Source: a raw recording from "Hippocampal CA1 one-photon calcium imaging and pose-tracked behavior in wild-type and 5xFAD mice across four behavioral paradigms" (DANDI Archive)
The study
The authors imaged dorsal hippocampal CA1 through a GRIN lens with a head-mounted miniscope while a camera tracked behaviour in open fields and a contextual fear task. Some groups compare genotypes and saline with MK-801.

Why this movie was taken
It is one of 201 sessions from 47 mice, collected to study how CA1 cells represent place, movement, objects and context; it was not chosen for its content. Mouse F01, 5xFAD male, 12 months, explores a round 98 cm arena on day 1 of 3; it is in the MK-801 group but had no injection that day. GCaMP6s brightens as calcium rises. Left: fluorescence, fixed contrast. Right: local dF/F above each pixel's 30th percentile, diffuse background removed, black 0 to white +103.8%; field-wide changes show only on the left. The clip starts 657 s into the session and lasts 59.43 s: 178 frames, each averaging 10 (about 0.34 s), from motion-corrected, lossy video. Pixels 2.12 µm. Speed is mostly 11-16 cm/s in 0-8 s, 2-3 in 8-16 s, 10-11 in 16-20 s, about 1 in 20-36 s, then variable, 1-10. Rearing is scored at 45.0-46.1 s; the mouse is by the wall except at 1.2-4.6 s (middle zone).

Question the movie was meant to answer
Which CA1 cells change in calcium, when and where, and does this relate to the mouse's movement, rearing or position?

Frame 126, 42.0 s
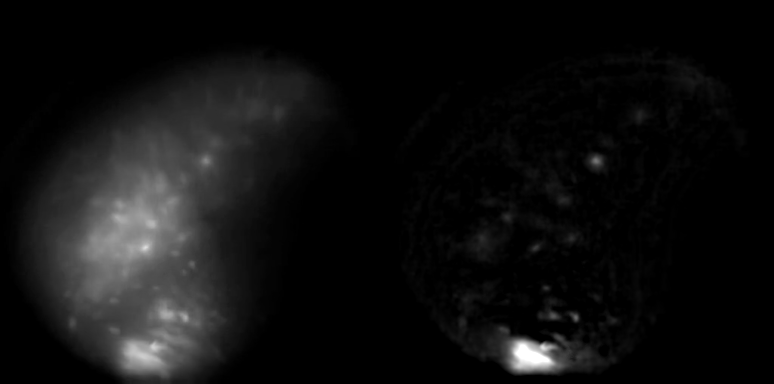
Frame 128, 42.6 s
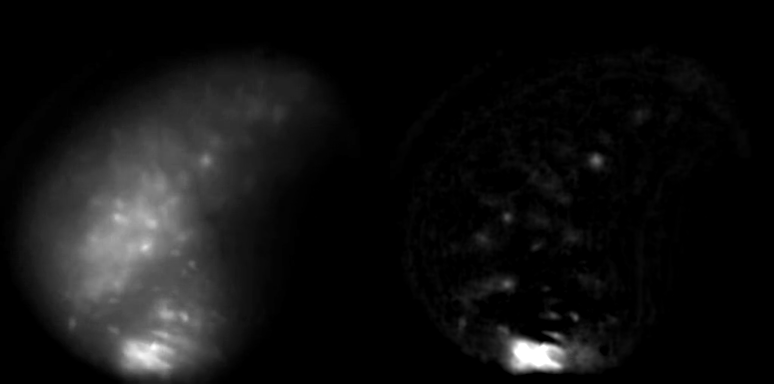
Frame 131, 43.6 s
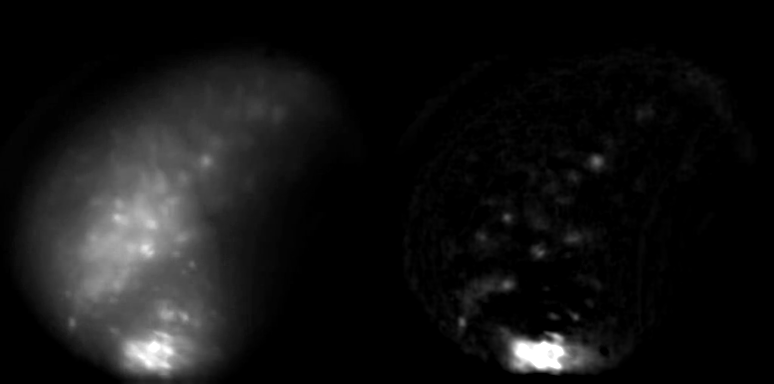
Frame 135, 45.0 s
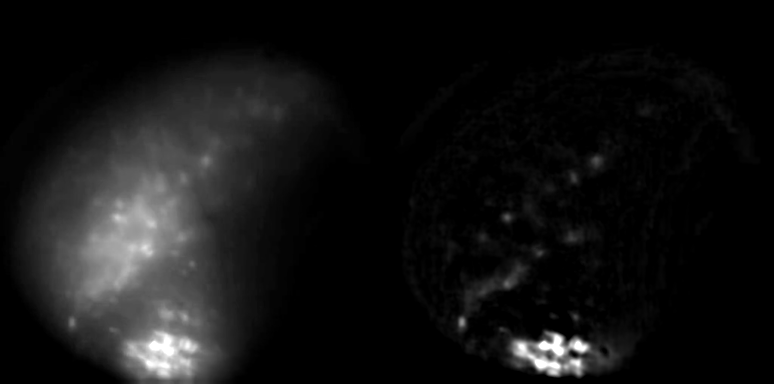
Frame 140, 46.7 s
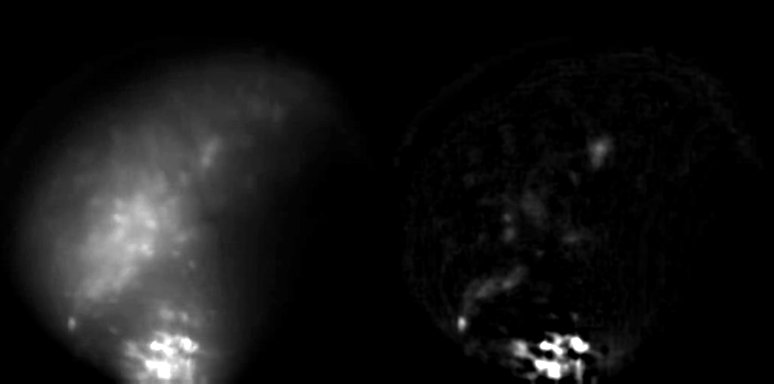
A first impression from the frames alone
A distant isolated cell follows the rim event's time course. Frames show this cell faint at about 42 s, distinct by 43.6 s, strongest around 46-49 s, then slowly dimming but still visible at 59.4 s. This rise and long decay resemble the rim sources, although it sits apart from them. A faint haze extends from the patch toward its position at about 42 s. Inference: the event may spread in both directions along the rim, or a shared input may drive both places. The notes treat the cell mainly as a position landmark.

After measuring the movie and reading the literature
Remote cell lights up with calcium patch twice
In one mouse, a single cell roughly a tenth of a millimetre or more from a slowly spreading bright calcium patch brightened along with it in both movies, on two days, but nothing shows a signal travelling from the patch to the cell.

Tests that failed or could not be run come first. There is no ordered delay along the rim, and no delay at all is needed between patch and cell. The drive is not shown to come from the patch itself, because field-wide signals fit nearly as well on day 1. No field potential, full session or low-titre control was available, so the cause of the patch is untested.

What is seen is real. A bright patch starts at the lower edge of this CA1 field at 39.6 s and peaks at 46 s. A single cell, about 130 µm from its saturated core though only 51-61 µm from its halo, rises from 15.6±2.3 to 65.5 grey levels above its surround, crosses noise at 41.6-42.3 s, peaks near 50 s and is still raised at the end. The image barely moves, and none of 400 random positions comes near it in both sessions. Next day, under MK-801, the field registers within 0.3 px, the same edge lights up and the same cell rises again. That is 1 cell, 2 of 2 events, 1 mouse.

The cell peaks later and fades more slowly than the patch. I first read that as a 3-4 s lag. It is better explained by kinetics: the patch signal passed through a single 6-7 s decay, with no delay, matches the cell at r 0.998 and 0.990, and added delay worsens the fit. Joint or driven activation is therefore favoured over a front reaching the cell. A neighbour between patch and cell is not recruited on day 1 and does not lead on day 2, and the patch moves away from the cell. But a plain 8 s box fits at 0.98, and on day 2 the mid-rim haze fits as well as the patch, so the match does not identify the source. Of 29 isolated sources, 9 rise on day 1 and 7 on day 2, but only 2 in both, this cell being one.

The patch most resembles the 'microwaves' reported after high-titre AAV delivery of calcium indicators (PMC11265795); this virus was also about 1e13 vg/ml. The core here is smaller and its apparent speed equal or faster. One of four other mice, wild-type F34, shows a patch-like event, so 5xFAD may not be required.

The record does not mention the event and no paper was found. What is left as new is small: one remote cell that joins twice. Its rise precedes the scored rearing at 45.0 s; place coding was not tested. Users should treat this transient with caution.

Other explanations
1. Spread along the imaged rim in both directions: about 7%. For: later threshold crossing in the cell; in S2 an intermediate cell joins at 31.9 s. Against: no ordered rim delay; that cell is not recruited in S1 (r -0.16) and does not lead in S2 (target 31.6 s); best delay is zero; patch moves away from the target.
2. Field-wide shared drive rather than the patch: about 25%, overlaps the best explanation. For: the field brightens with the patch, S1 field signals fit as well, 9 of 29 isolated sources rise in S1 and 7 of 29 in S2. Against: only 2 of 29 (this cell and one other) rise in both; S2 field fits are worse.
3. Scattered light, ring error or motion: about 4%. Against: checks. For: ring trace also fits at zero delay (0.997, 0.974), halo comes within 51-61 µm.
4. Coincident place or behaviour coding: about 10%. One transient per clip, both near the patch; this cell was picked from S1, so only S2 is an independent test. Position and posture were not tested.
5. Focal seizure or spreading depolarization as the nature of the patch: about 15%, overlaps the above. Against: confined, recovers in seconds, mouse keeps moving; a patch in wild-type F34. No LFP.

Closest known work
PMC11265795 (Masala et al. 2024, eLife; passages opened), nearest: aberrant calcium 'microwaves' in CA1/CA3 after AAV-Syn GCaMP at about 1e13 vg/ml; 200-300 µm, 5-25 µm/s, plateau-like, recruiting neighbouring cells. Same: high-titre AAV GCaMP6s in CA1, confined slow event. Differs: two-photon and synapsin there, CAG and one-photon here; smaller core (113-154 µm) and equal or faster apparent speed (24-47 µm/s, S1 fit R² 0.53) here. Left as new: one isolated cell outside the core co-active in 2 of 2 events; the passages read do not describe this, but the whole paper was not read.
PMC4770289 (kainate CA1 miniscope; passages opened): whole-field spreading waves, half-width about 31 s, after proconvulsant.
PMC12405281 (5xFAD CA1 miniscope plus LFP; passages opened): no such spreading event in the passages read.
PMC6418290: abstract only (photometry, no cells).

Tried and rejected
Came out against the first reading: ordered delay along the rim (none outside the patch); a conduction lag (zero delay plus 6-7 s decay fits better, so my earlier 'consistent 3-4 s lag' is withdrawn); long decay as a marker (neighbours have 5-9 s half-decays without a patch); patch-specific drive (not specific).
Registration for motion: rejected motion. Ring gain and 400-position null: rejected scatter as sole cause. Patch clipping (up to 14% of its box in S1, 13% in S2): repeating with unclipped pixels gives the same result.
Processing: traces use the left fluorescence panel, so the 30th-percentile baseline and background removal of the right panel cannot create them. Averaging 10 frames (0.34 s) cannot make a multi-second event but hides shorter delays. Lossy compression and the authors' motion correction cannot explain a repeat at the same cell. One-photon projection could hide spread above or below focus. Excerpts of 59 s, possibly chosen for activity, prevent any rate or chance estimate for the session.

